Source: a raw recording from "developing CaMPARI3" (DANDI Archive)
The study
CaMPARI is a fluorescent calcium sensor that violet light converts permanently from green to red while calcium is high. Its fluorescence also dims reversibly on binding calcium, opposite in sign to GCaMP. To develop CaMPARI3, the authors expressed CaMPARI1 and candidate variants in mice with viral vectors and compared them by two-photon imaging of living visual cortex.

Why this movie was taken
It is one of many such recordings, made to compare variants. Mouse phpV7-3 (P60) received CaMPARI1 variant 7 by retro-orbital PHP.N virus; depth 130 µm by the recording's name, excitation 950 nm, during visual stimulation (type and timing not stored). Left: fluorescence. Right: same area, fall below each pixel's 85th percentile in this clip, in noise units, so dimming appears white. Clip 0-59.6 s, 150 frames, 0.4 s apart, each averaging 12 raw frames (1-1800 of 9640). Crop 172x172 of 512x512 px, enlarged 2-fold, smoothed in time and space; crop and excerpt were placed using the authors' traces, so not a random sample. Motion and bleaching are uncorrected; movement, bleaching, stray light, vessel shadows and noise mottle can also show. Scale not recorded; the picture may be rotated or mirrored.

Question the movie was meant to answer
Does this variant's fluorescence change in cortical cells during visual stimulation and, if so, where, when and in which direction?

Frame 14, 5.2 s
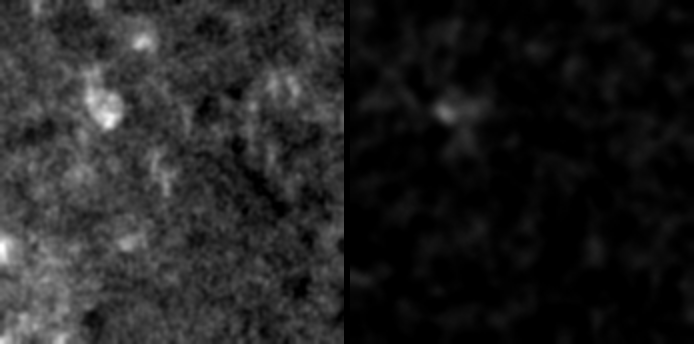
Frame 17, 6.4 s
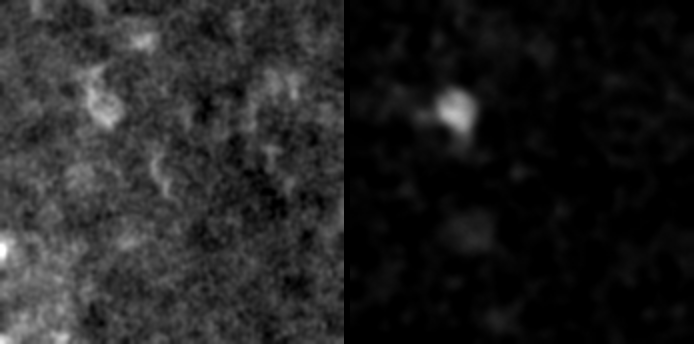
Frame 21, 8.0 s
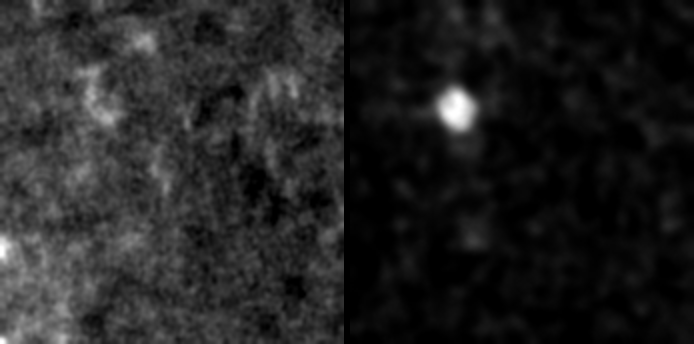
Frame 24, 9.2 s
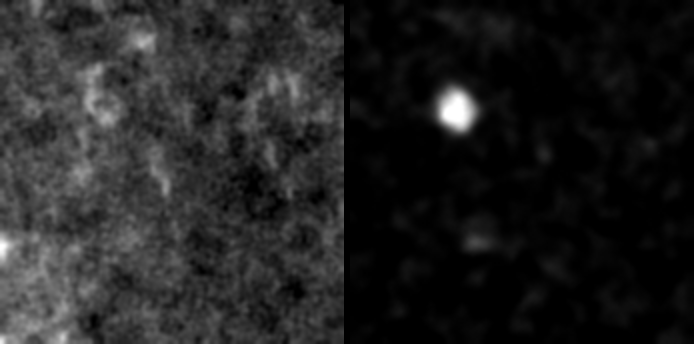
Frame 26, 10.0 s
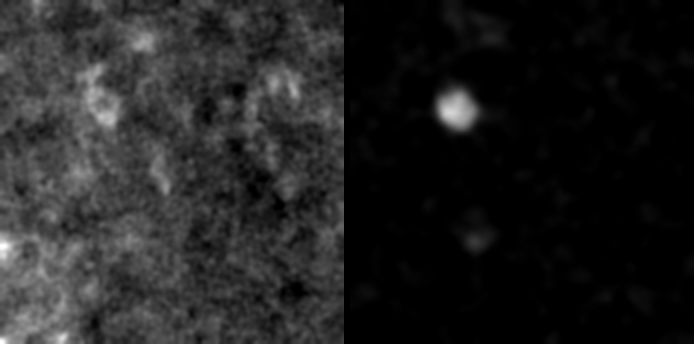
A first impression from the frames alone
Three dimmings start just under 8 s apart, shrink, then stop for about 36 s. Shown: the cell dims from about 4.8, 12.4 and 20.0-20.4 s, each time less, and shows no comparable event afterwards. Known: mouse visual cortical neurons are often tuned to orientation or direction. Inference: near-regular onsets suggest external pacing, and a large, a medium and a small response could be neighbouring stimuli on one flank of a tuning curve. Adaptation, a passing arousal state or spontaneous bouts would also fit. If eight stimuli follow an 8 s cycle, which is a guess, the strong event should return about 64 s later, outside this clip. Three intervals-worth of events in a clip chosen for activity is little evidence of a rhythm.

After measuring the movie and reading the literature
One clear dimming, possibly on an 8-second cycle
A visual-cortex cell dims strongly once, weakly again 16 seconds later and doubtfully in between, and a faint tissue-wide dimming in five of six recordings leans toward the same 8-second beat, as an ordinary moving-grating display would give, but the rhythm is not proved.

The ringed cell dims strongly once, from about 4 s, and recovers over many seconds. Of the three reported events, two stand out on the soma from chance variation: the first by a wide margin (z 24.4), the third modestly (4.4, against at most 3.4 in 39 late windows), and the second not at all (1.9, against 3.1). In a stricter fixed window the third also fails (3.9, against 4.1).

The shrinking sequence does not hold. The second dip begins while the cell is still about 55 units below its earlier level, and the display, which shows distance below a fixed high level, adds this leftover to it. From its own start the second drop is about 14 units and the third about 29, in the same order for all 12 combinations of mask and background weight; a model with summed responses makes them equal. Three amplitudes cannot be read as a flank of a tuning curve. After 25 s, none of four expected onsets gives a clear dip in this cell.

Is there outside pacing? Tests against it come first. A free search for a common period peaks near 8.1 s, but offsets drawn at random do as well 56% of the time. Leaving out each clip's steepest fall, which the clips were selected to contain, weakens the timing agreement to p=0.067, or 0.108 for the five other movies. One movie of six leans the opposite way, and the main clip alone prefers 4.1 s. In favour, at the phase fixed beforehand, onsets at 4 s plus multiples of 8 s, five of six movies agree (p=0.018; five others alone 0.043). The four supporting others come from this mouse and three more. This is suggestive only.

The stronger support is a protocol, and it is inference. No timing is stored and I found no CaMPARI3 paper. PMC9871923, on CaMPARI1 and CaMPARI2, used 4 s gratings in eight directions, 4 or 8 s of gray, and five repeats, at 950 nm and 30 Hz. Forty 8 s trials take 320 s; this recording lasts 321 s. If gray comes first, the first grating falls at 4 s, where the strong dimming begins.

What is seen: one strong, one modest and one doubtful dimming. What is untested: stimulus alignment, direction preference, adaptation, arousal, screen light, blood flow. Averaging and smoothing could not make the strong event; the display inflated the second, and excerpt choice may have helped the rhythm.

I put 8 s stimulus pacing at about 70% and score the finding low: a known sensor response, probably on a known display cycle. The decisive check is this cell's trace at 68 s and every 64 s after, with the stimulus log.

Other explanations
1. Spontaneous bout in event 1, with slow recovery and event 2 a shared background dip: about 20% for the series. For: event 2 not soma-specific; period not independently identified. Against: start time fits the expected first grating; event 3 exceeds its late-window null.
2. Adaptation or a first-stimulus transient, within 8 s pacing: about 25% as reason for the sizes. For: event 1 would be the first stimulus. Against: event 3 is equal to or larger than event 2.
3. Arousal or movement: below 10%. Lateral displacement not seen; depth movement and arousal untested.
4. Screen light or haemodynamics in the field dips: about 20% for that part, untested; neither predicts a soma z of 24.4.
5. Clip selection: clips were placed on the clearest dip, and dropping the steepest fall weakens the timing result. About 20% that the cross-movie phase agreement is chance or selection.

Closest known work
Nearest: PMC9871923 (opened): grating-evoked dimming in V1 with CaMPARI1/2, 8 directions x 5 repeats, 4 s grating + 4 or 8 s gray, 950 nm, 30 Hz; median peak about -0.105 for CaMPARI1. Differs: sensors and viral delivery. Left as new: nothing beyond one cell's trace with variant 7.
PMC6202339 (opened): CaMPARI2 dimming to eight directions in V1; 4 s + 8 s cycle.
PMC10570384 (opened): CaMPARI2 photoconversion; jGCaMP7s control used a 4 s + 4 s cycle.
PMC5519560 (opened): grating responses of neuropil more reliable than of cells; GCaMP6s/OGB.

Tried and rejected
Free period scan over six movies: peak near 8.1 s but p=0.56, so withdrawn as evidence; 12 s scores 0.08 against 0.29 for 8 s in that scan. Period in the main clip alone: inconclusive. Leave-one-movie-out at phase 4.0 s: p 0.002-0.063; without steepest falls 0.020-0.144. Lateral drift: not seen. Saturation: minor. Tuning-flank reading: rejected, since the order of events 2 and 3 reverses or ties. Late soma dips: none clear. 64 s recurrence: not testable.
Processing: 12-frame averaging, 0.4 s smoothing and the 2-fold enlargement cannot make a dip lasting several seconds; the percentile display makes event 2 look larger; clip placement guaranteed one large dip and could favour the timing result.

